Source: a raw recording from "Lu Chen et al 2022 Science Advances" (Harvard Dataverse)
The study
The authors recorded calcium signals and behaviour in awake, head-fixed mice given air, heat or von Frey filament stimuli to the face, with whiskers intact or trimmed off; their code scores stimuli, whisking and wiping. Six mice had six miniscope sessions each; other mice had fibre photometry.

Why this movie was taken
It is one excerpt of the heat, whiskers-intact session of C57 mouse c2h1, on a wheel, not chosen for its content. A one-photon miniscope images synapsin-GCaMP6f (brighter when calcium rises) in layer 2/3 of barrel cortex, around the C2 barrel. A halogen lamp heats the whisker pad; it is on in frames 21-46 (121.6-126.7 s) and 121-146 (141.6-146.8 s). Left: smoothed local dF/F, broad background changes subtracted; black is each pixel's 30th percentile, white +10.8%. Vessel outlines there can come from motion or blood volume. Top right: raw fluorescence, half size. Bottom right: camera view of the mouse, log contrast, nearly dark with the lamp off; whisk cycles are not resolved. 160 frames, 0.2 s each (mean of 4), 117.6-149.6 s of a 40-min recording. Brain panels are rigidly motion-corrected. Camera sync is approximate; sub-second lags are unreliable. Pixel size unknown.

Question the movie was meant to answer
Does calcium activity in barrel cortex, or the mouse's visible behaviour, differ between lamp-on and lamp-off periods, and if so where and when?

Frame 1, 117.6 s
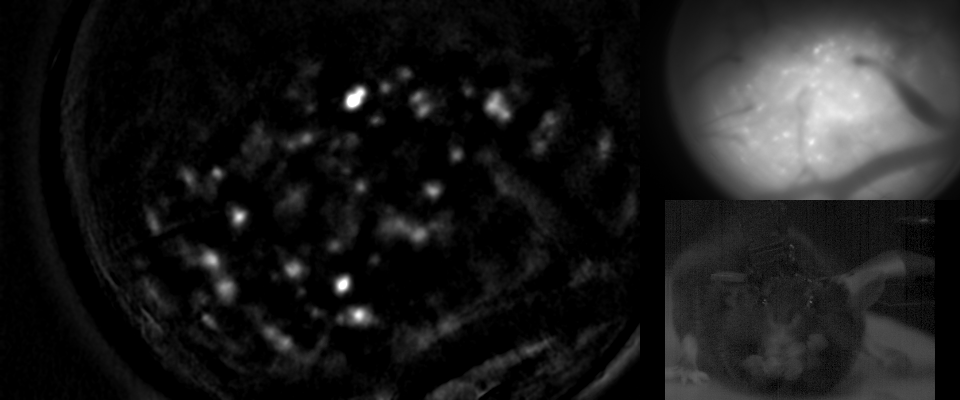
Layer 2/3 neurons of the mouse's barrel cortex are already active before any heat arrives. Several dozen compact, soma-sized GCaMP6f spots stand above their own baselines, a few of them strongly, scattered among dim neighbours rather than lit as one block. Because GCaMP6f reports calcium entering mainly during spiking and decays over hundreds of milliseconds, each spot probably marks a cell, or a few blurred together by one-photon imaging, that has fired recently. Large surface vessels cross the raw image as dark bands where blood absorbs light.

Normally, whisker follicle afferents of the trigeminal nerve drive brainstem, then thalamus, then layer 4 barrels, which excite layer 2/3. Firing here is typically sparse and is also shaped by whisking, locomotion and arousal. Radiant heat should instead recruit thermosensitive and nociceptive trigeminal fibres in the skin, whose input to this cortex is less well defined; warming may also provoke whisking or wiping, which would bring in touch and motor-related signals.

The lamp is off, but the mouse can be made out facing the camera with a hind paw planted beside the body and its pale forepaws raised around the snout, as in facial grooming. The forepaws blur into several outlines, so they are probably moving. This scattered activity is therefore a baseline that may already contain self-touch, not a resting one.

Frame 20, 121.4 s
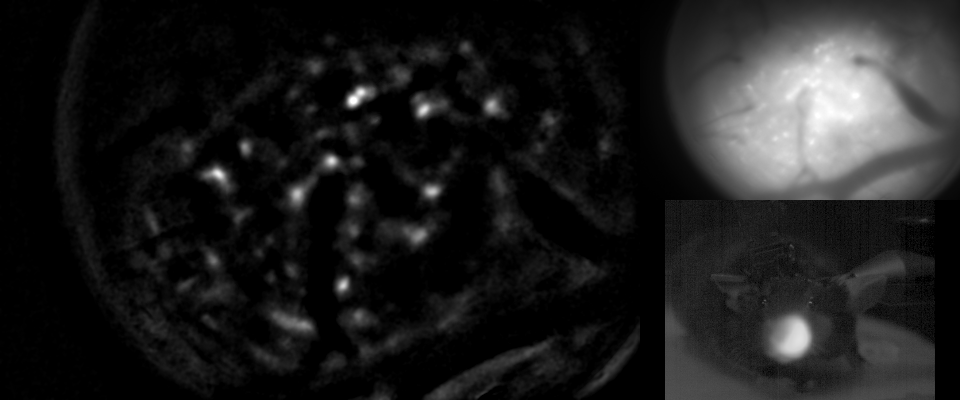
The mouse grooms its face with both forepaws and then starts stepping, and barrel cortex changes its active cells at that switch, before heat can explain it. From 117.6 to about 120.4 s the forepaws rise to the snout, part and drop away in repeated strokes while a hind paw stays planted, so face wiping needs no lamp in this mouse. During these strokes largely the same layer 2/3 cells stay active and many slowly dim, so paw contact with the face does not by itself recruit many new ones.

From about 120.2 s, different GCaMP6f spots brighten as several earlier ones fade, and by 120.8 s the trunk has shifted and the paws are down near the wheel. Raw fluorescence across the tissue also climbs by roughly a tenth between 120.0 and 121.4 s. This fits movement and arousal driving a diffuse neuropil and out-of-focus calcium signal, with sparse groups of neurons above it; blood-volume change could contribute. The central vessel looks darker only because the tissue beside it brightens more than it does, so new spots along its edges are weaker evidence of spiking than those elsewhere.

Lamp light has just reached the snout, so later heat responses must be judged against a cortex and body already in transition.

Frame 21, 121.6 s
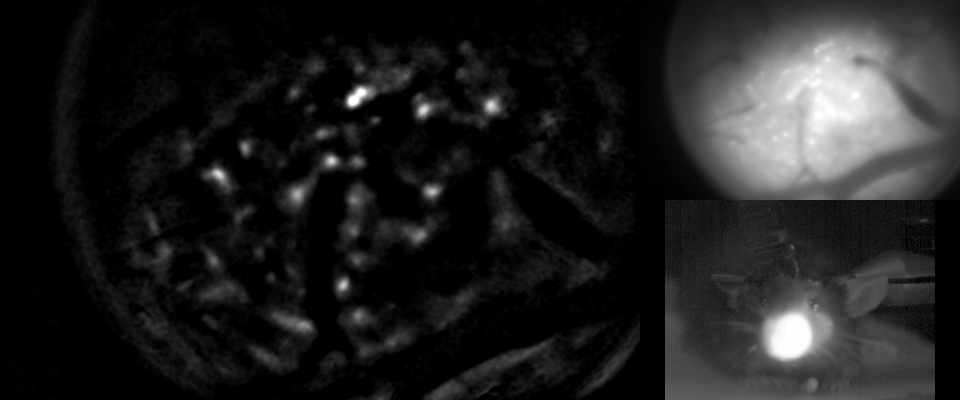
The lamp now fully illuminates the snout, and barrel cortex simply continues the rise that began before it. Largely the same layer 2/3 cells remain active as 0.2 s earlier; a few are brighter, including one of the pair near the upper centre, and none dims clearly. These gains extend the earlier trend, with GCaMP6f adding its own lag to firing that preceded the light, so nothing here marks a separate heat response.

A delay is expected. The lamp must first warm the skin enough to open heat-gated channels such as TRPV1 in trigeminal endings; that warming, rather than conduction along these short nerves, is probably the slow step. The signal must then pass through brainstem and thalamus before it could alter cortical firing.

Both whisker arrays now show, fanned out beside the snout, because they are lit; this does not show that whisking has begun. Pale, rounded forms low beneath the chin are probably forepaws, set down on the wheel after grooming. No wipe is visible.

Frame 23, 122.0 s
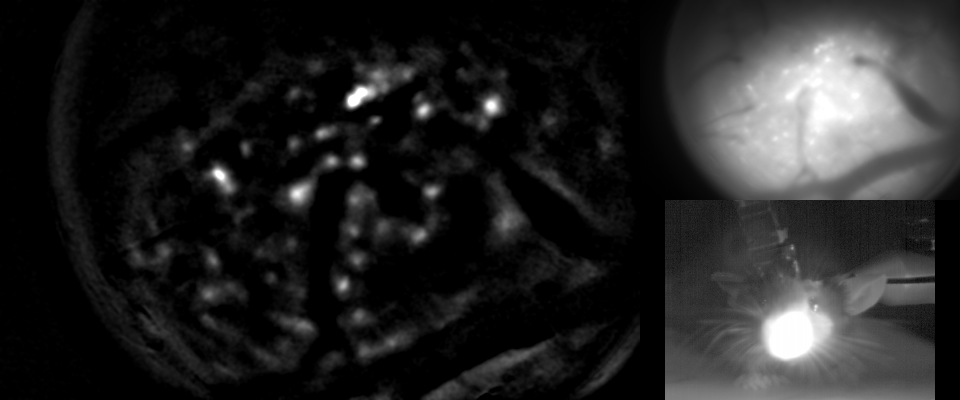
The mouse is moving its body and probably whisking, and layer 2/3 keeps adding active cells. Its whiskers spread into broad, blurred, curved fans by 121.8-122.0 s. The lamp is still brightening, which exposes more hairs, but their new curvature and smearing suggest real movement, though single whisk cycles cannot be resolved. The probable forepaws beneath the chin shift to one side and blur, and a pale body part beside the whiskers disappears, as expected if the animal is stepping or adjusting posture; no paw reaches the face.

In layer 2/3, the active upper-centre pair stays bright, while a cell beside the central vessel and others farther from it brighten steadily. Gains far outnumber losses, and raw fluorescence of the whole tissue is still creeping up, so this is net recruitment rather than turnover. Whisker reafference or arousal could drive it. Heat is possible but hard to separate, since movement and the cortical rise both preceded the lamp and only about 0.4 s of heating has passed. Diffuse brightening beside the large oblique vessel may be neuropil signal, haemodynamic or motion-related.

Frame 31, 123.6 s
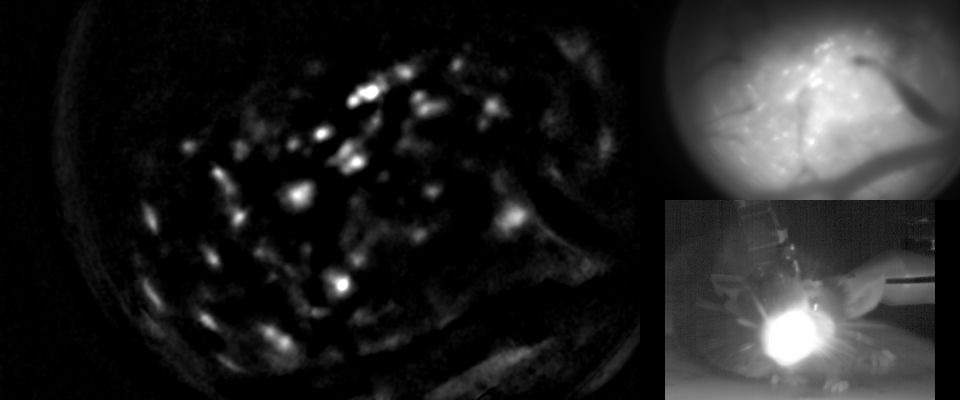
About two seconds into heating, layer 2/3 has recruited a broad set of neurons, about half as many again as when the lamp came on, while the mouse shifts its paws and then plants them. The GCaMP6f spot beside the upper central vessel brightens to about 123.2 s, then eases; one beside its lower end climbs mainly after 123.0 s. New compact spots also appear away from large vessels, while the upper-left cell dims. These staggered rises suggest separate bursts of spiking, not one synchronized heat volley.

Meanwhile, raw fluorescence of the whole tissue falls by about 7% from 122.0 to 123.6 s, so the diffuse signal and the bright spots part company. The central vessel's dark outline fades as the tissue around it dims, which needs no change in the vessel. The patch beside the oblique vessel becomes compact, so it is probably at least partly neuronal.

Forepaws spread beneath the snout and another paw appears to one side, none wiping the face; the whisker fans change shape. Skin warming could now contribute, but recent movement, whisker reafference and arousal could explain the same recruitment.

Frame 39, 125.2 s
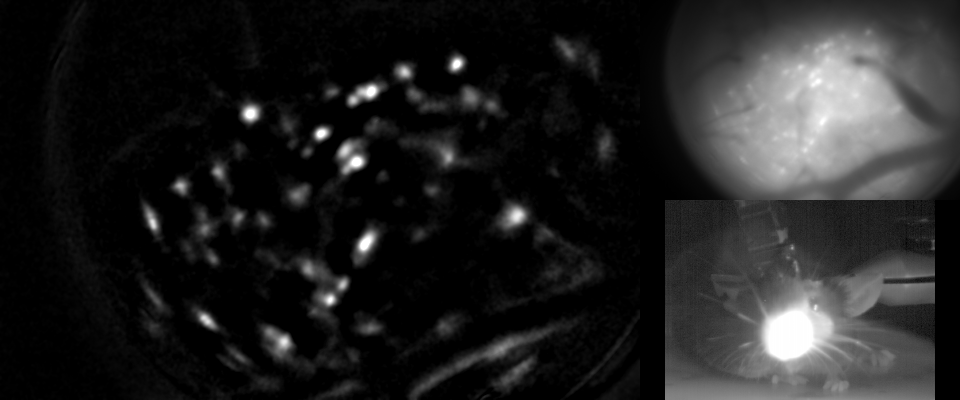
Layer 2/3 reaches and holds its strongest activity so far, at about 124-125 s, although the mouse has stopped stepping. The two forepaws stay planted below the snout from about 124.0 s and none rises to the face. The whiskers are sharper and more curved by 125.2 s, suggesting slower movement or a held posture, though fast whisking cannot be excluded. Current stepping therefore cannot explain this plateau.

A cell at the upper left, away from large vessels, emerges near 124.2 s and brightens steadily, as does an elongated spot beside the central vessel. Climbs lasting about a second probably reflect repeated spiking, because one brief burst would peak sooner with GCaMP6f. Meanwhile, the large spot left of that vessel and the one near its lower end fade, probably as firing drops and calcium is cleared.

There is turnover, but on top of roughly one and a half times the active set seen at lamp onset. After over three seconds of warming, a heat-related input is plausible here, as are unseen whisking, lasting arousal and momentum from the preceding movement; one trial cannot separate them. The streak growing along the large lower vessel is more likely blood volume or motion than spiking.

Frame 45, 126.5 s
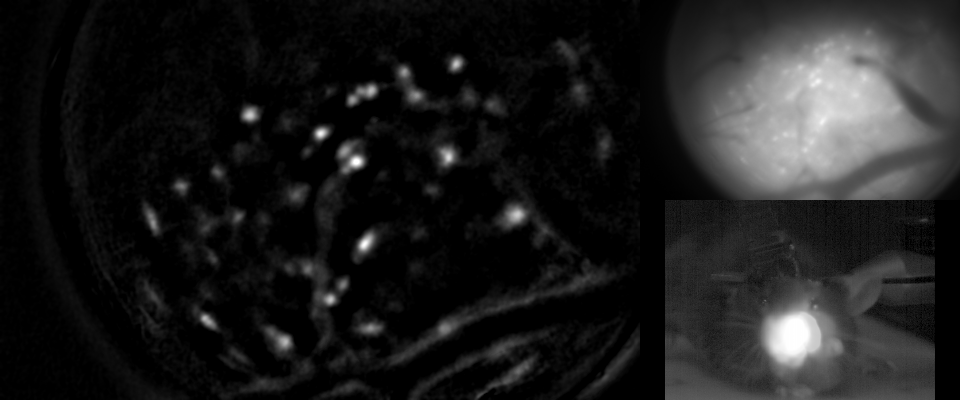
The mouse now raises its forepaws to its heated snout, the first likely face wipe of this lamp period. Its whiskers change shape and blur by 125.9 s; a paw then lifts beneath the snout at 126.1 s, about 4.5 s after lamp onset, and paws overlap the snout at 126.3-126.5 s as the lamp begins to dim. After more than four seconds of warming, this fits a nocifensive reaction, probably run largely by brainstem and motor circuits. Ordinary grooming remains a real alternative, because the mouse was already stroking its snout with both paws before the lamp.

Layer 2/3 shows no matching surge; its active set has been shrinking since before the paws rose. One cell right of the upper central vessel brightens into a compact spot, mostly before the paws arrive, while many others, including the upper-left cell, dim. Paw contact should deflect whiskers, but approximate camera sync leaves little time to judge that response.

The central vessel's bright streak grew gradually as the tissue around it dimmed, so it began before the wipe. The lower vessel's edge and the optical rim change with the paw movement itself, which fits brain displacement.

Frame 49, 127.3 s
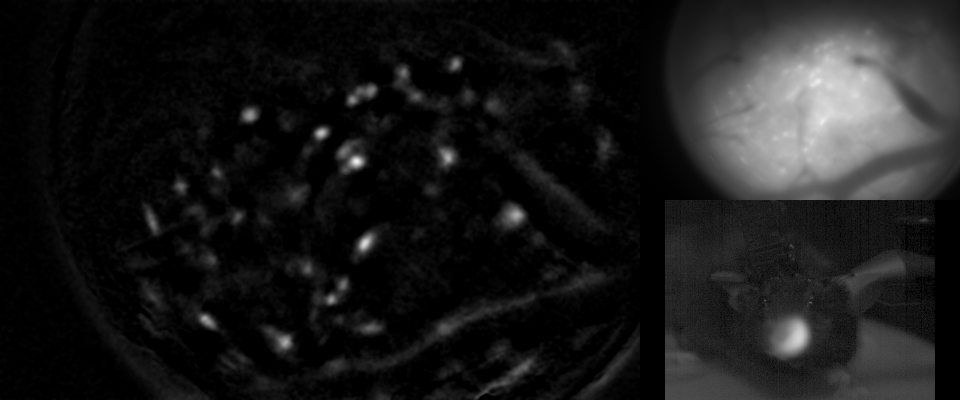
The mouse ends its brief paw contact as the lamp goes out, while layer 2/3 goes on dimming gradually without a surge. By 126.7 s the overlapping paw has left the snout and one paw sits below it. No second stroke follows by 127.3 s, though the trunk and paws are shifting again. One ear becomes clearer by 127.1-127.3 s even as illumination falls, so it has probably moved. The lit snout fades over several frames, probably as the filament cools; warmed skin should also lose heat gradually, so afferent drive need not stop at once.

Largely the same cells remain visible and no new one joins. The cell right of the central vessel, the compact patch near the oblique vessel and the upper-left cell each lose only about a fifth to a quarter of their signal, and the strongly bright area is roughly half what it was at the wipe. Such a slow decline suggests firing that tapers rather than stops, because GCaMP6f should decay further over 0.8 s after one burst. It began before the lamp went out, so lamp-off did not start it.

The central vessel's signal collapses by 126.9 s, the large lower vessel weakens, and the oblique vessel brightens. These rapid swaps soon after the wipe fit brain movement better than spiking.

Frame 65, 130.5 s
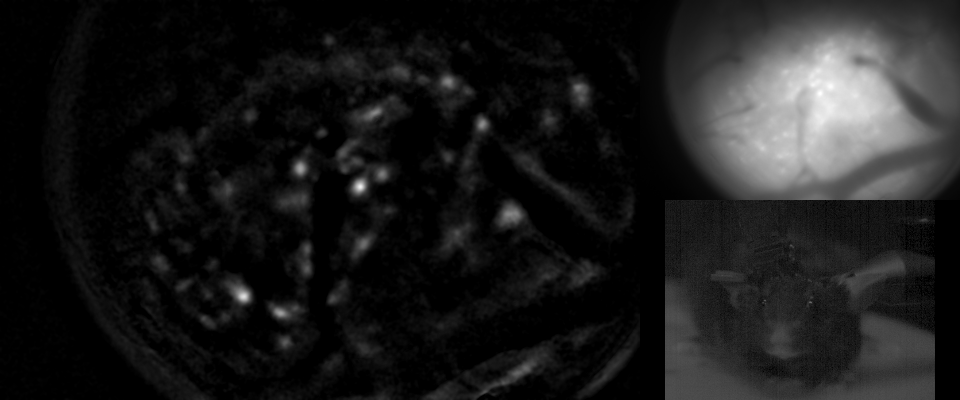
With the lamp off, the mouse goes back to wiping its face, and layer 2/3 exchanges its active cells without exceeding the set seen under the lamp. At 128.1 s both forepaws are raised around the snout, and at 129.3 s they stroke it again, with more steps between and a paw lifted beside the face at 129.7 s. These strokes, seconds after heating, fit lingering discomfort from warmed skin, but they also resemble the grooming seen before the lamp.

Between 127.9 and 128.9 s many weak, compact GCaMP6f spots join the active set, especially left of the central vessel, as about as many others fade; by 130.5 s the set has thinned well below its level late in heating. The cell right of the upper central vessel fades after 127.9 s, one near the lower left becomes prominent by 129.5 s, and another beside the central cluster brightens sharply by 130.5 s, suggesting staggered bouts of spiking. Whisker deflection by the paws, movement, arousal or residual heat could each contribute.

Raw fluorescence of the whole tissue rises about 8% by 129.5 s. The vessels therefore look darker by comparison without darkening themselves, so dilation is not shown. The streak trailing from the spot at the oblique vessel's tip is uncertain as neural signal.

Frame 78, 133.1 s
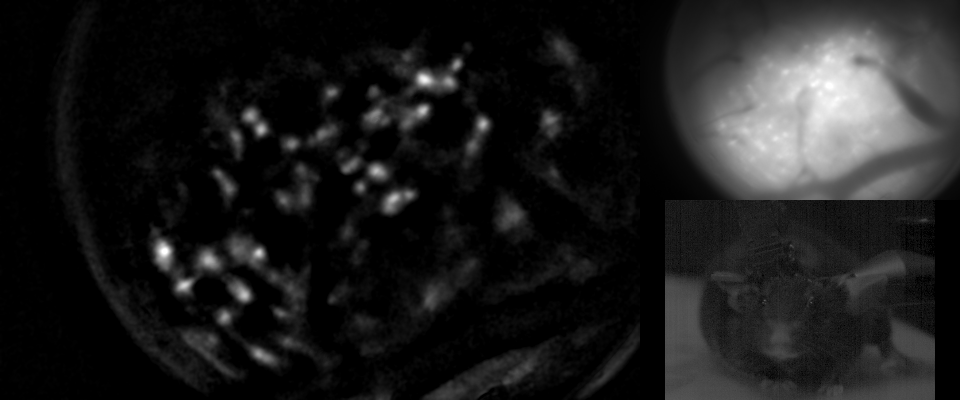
Layer 2/3 now recruits a broad set of neurons 4-6 s after the lamp went out, as the mouse wipes its face once more and then steps. At 130.7 and 131.1 s a forepaw lies against the snout and cheek; from about 131.3 s the paws are back down and the paws and trunk keep changing position, probably in stepping, with no further wipe visible.

By 130.9 s many compact GCaMP6f spots rise across the upper field, so this start coincides with the wipe and could carry whisker deflection by the paw. A cell in the upper left brightens until about 131.7 s, then dims as its neighbour appears, and the bright cell beside the central cluster fades as adjacent ones strengthen. From 132.3 s the weight shifts to a lower-left group, which is strongest at 133.1 s and also brighter in the raw image, supporting a real calcium rise.

Self-touch, locomotion, accompanying whisking and arousal explain this recruitment more simply than residual heat, which should be waning, though whiskers cannot be seen in the dark and cooling skin remains possible. The regional shift might reflect different barrels or changing whisker input. Some lower-left spots are stretched diagonally, so brain motion may distort their shapes and amplitudes.

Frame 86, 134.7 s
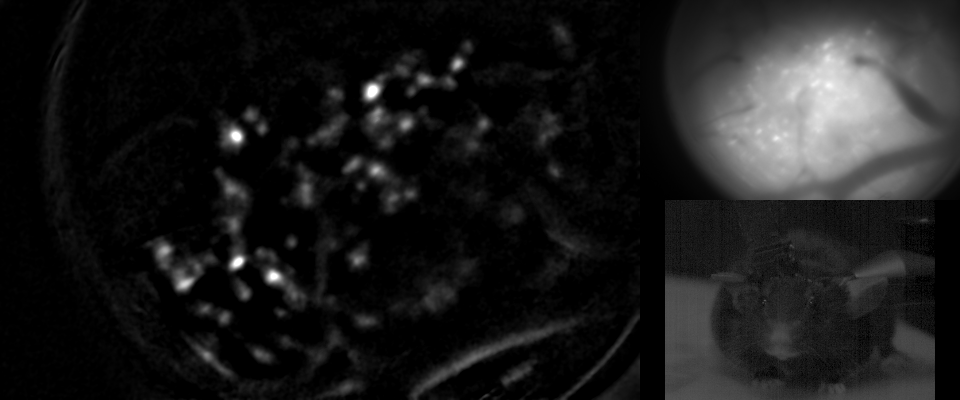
Layer 2/3 activity peaks at about 133.5 s, with at least as many active neurons as at the height of heating, then narrows toward a smaller, strongly active set, 6-8 s after the lamp went out. One cell in the lower-left group brightens sharply by 133.7 s and stays bright. A dim, elongated spot at the upper left becomes an intense, compact one by 134.1 s, and an upper-centre cell climbs from about 133.9 to 134.7 s, while the central cluster and cells farther right dim. These staggered rises probably reflect separate bursts of spiking, while the dimming suggests reduced firing as calcium clears. Their compactness makes brain motion a poor explanation for these flares.

The mouse swings its trunk sideways until about 133.9 s, then changes posture little, with forepaws planted and no wipe visible. Less movement could withdraw broad drive, yet strong individual responses persist; unseen whisking remains possible. The lower vessel's edge and the optical rim sharpen by 133.7 s, more likely through brain displacement during the trunk movement than through neuronal activity.

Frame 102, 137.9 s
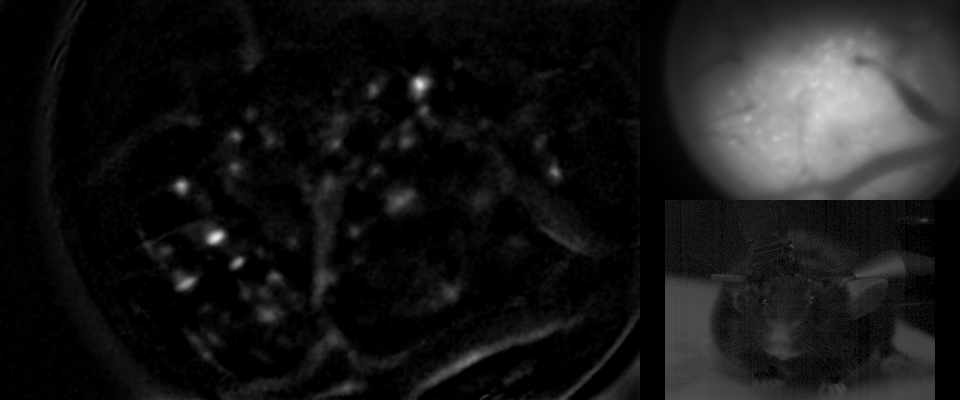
Layer 2/3 quiets as the mouse sits still, then a few different neurons fire. From 134.7 to 136.3 s most active cells dim together, including the intense upper-left and upper-centre ones, while the trunk and planted forepaws hardly move. The fade lasts over a second, longer than GCaMP6f needs to decay after one burst, so firing probably tapers as movement-linked drive and arousal fall. This fits movement as a main source of the recruitment that came 4-7 s after the lamp; it says less about the activity under the lamp, part of which also occurred while the mouse was nearly still.

By 136.9 s a neighbour to the right of the fading upper-centre cell flares, peaking near 137.3 s; two cells in the left group follow by 137.9 s. Sparse bursts therefore need no visible stepping or lamp heat, though unseen whisking could drive them.

The central and oblique vessels stand out as bright lines, but in the raw image they dim; the tissue around the central vessel dims more, by about 8% across the field. Falling diffuse calcium signal around the vessels explains this, so it is not evidence that they narrow.

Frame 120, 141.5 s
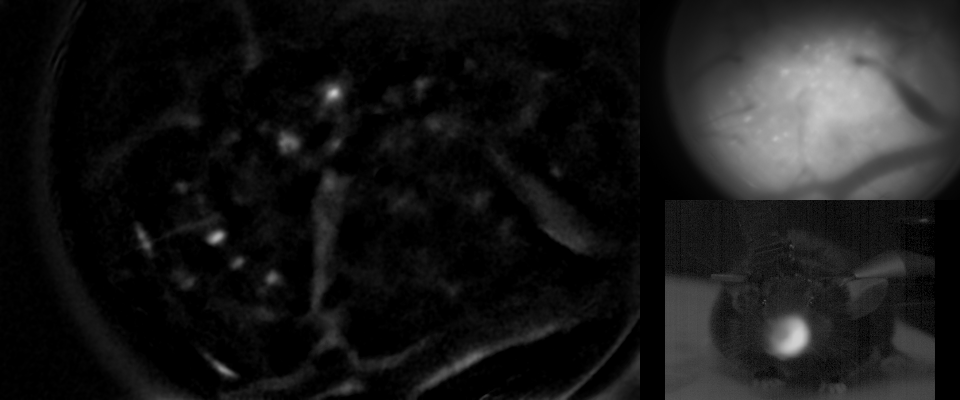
Layer 2/3 settles into a sparse state while the mouse sits still, a cleaner baseline for the second heating than the moving animal gave for the first. A few neurons still fire in staggered bouts: by 139.1 s a large spot left of the central vessel's upper end and another in the lower-left group flare, then dim over about two seconds, while a cell above the vessel rises more slowly and peaks near 140.3 s. With trunk and forepaws unmoved, these bouts need no visible movement, though unseen whisking or internally generated cortical activity could drive them. The large spot may blend several cells.

Most other cells fade by 141.5 s, when lamp light first reaches the snout. Because this quieting began earlier, heat cannot have caused it.

Raw fluorescence of the tissue slips a few per cent further, to its lowest level so far, as expected when movement-linked neuropil activity is low. The vessels stay smooth and stand out a little more as their surroundings dim. The thin streak emerging at the far left is elongated and lies near a vessel-like line, so it is uncertain as neuronal firing.

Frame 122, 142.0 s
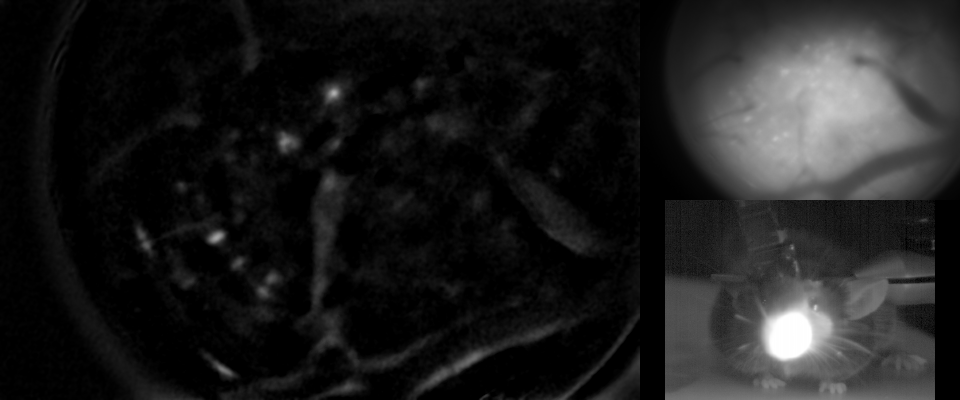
Barrel cortex does not respond in the first half-second of the second heating, and this time the mouse is still. The lamp brightens until the snout saturates the camera, but both forepaws stay planted in the same places. The whiskers, the facing ear and a paw at the side come into view, most likely because they are now lit. The whiskers look similar at 141.8 and 142.0 s, suggesting a held posture, though fast whisking would be averaged out.

In layer 2/3 the same few neurons remain active and most dim slightly, continuing the decline that began before the lamp. One exception is a weak spot that appears beside a lower-left cell by 141.8 s and persists; a single neuron is as likely to be spontaneous as lamp-driven. The light itself could also alert the mouse through its eyes, yet no startle or broad recruitment is visible. Skin warming has probably barely begun, so this does not rule out a slower heat response. The vessels also stay steady, arguing against brain motion.

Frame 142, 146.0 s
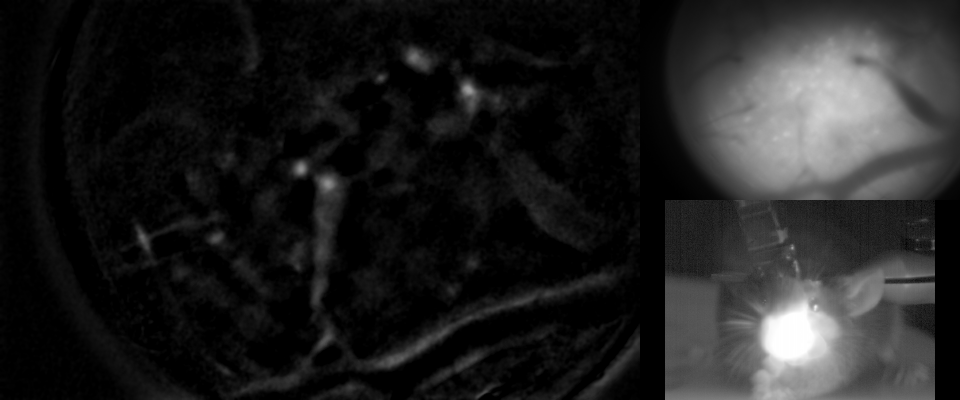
After more than four seconds of heating, the mouse abruptly breaks its stillness, while layer 2/3 shows only sparse turnover. Its forepaws stay planted through 145.6 s. At 145.8 s, about 4.2 s after lamp onset, the whiskers change shape and a paw appears beside the snout; by 146.0 s both paws have left their places and a pale forelimb lies across the lower edge of the glare, much as in the first trial. This is probably a wipe, though contact with the snout itself is hidden. The delay is similar to the 4.5 s of the first lamp period, and this time the mouse began at rest, so the nocifensive reading gains support. It rests on only two trials, and the mouse has also stroked its face with the lamp off.

Before this movement, from about 143.0 s, a pair of upper cells, a spot at the central vessel's upper tip and a lower-right cell flare, then fade to different degrees. Others follow by 146.0 s, including one left of that tip. Active cells nevertheless stay few, far fewer than under the lamp in the first trial while the mouse was similarly still, so heat alone does not guarantee broad recruitment. Heat could contribute to these flares, but similar staggered bouts occurred with the lamp off, and unseen whisking remains possible.

The lower vessel's edge sharpens only as the body moves, so brain displacement is the likelier cause there.

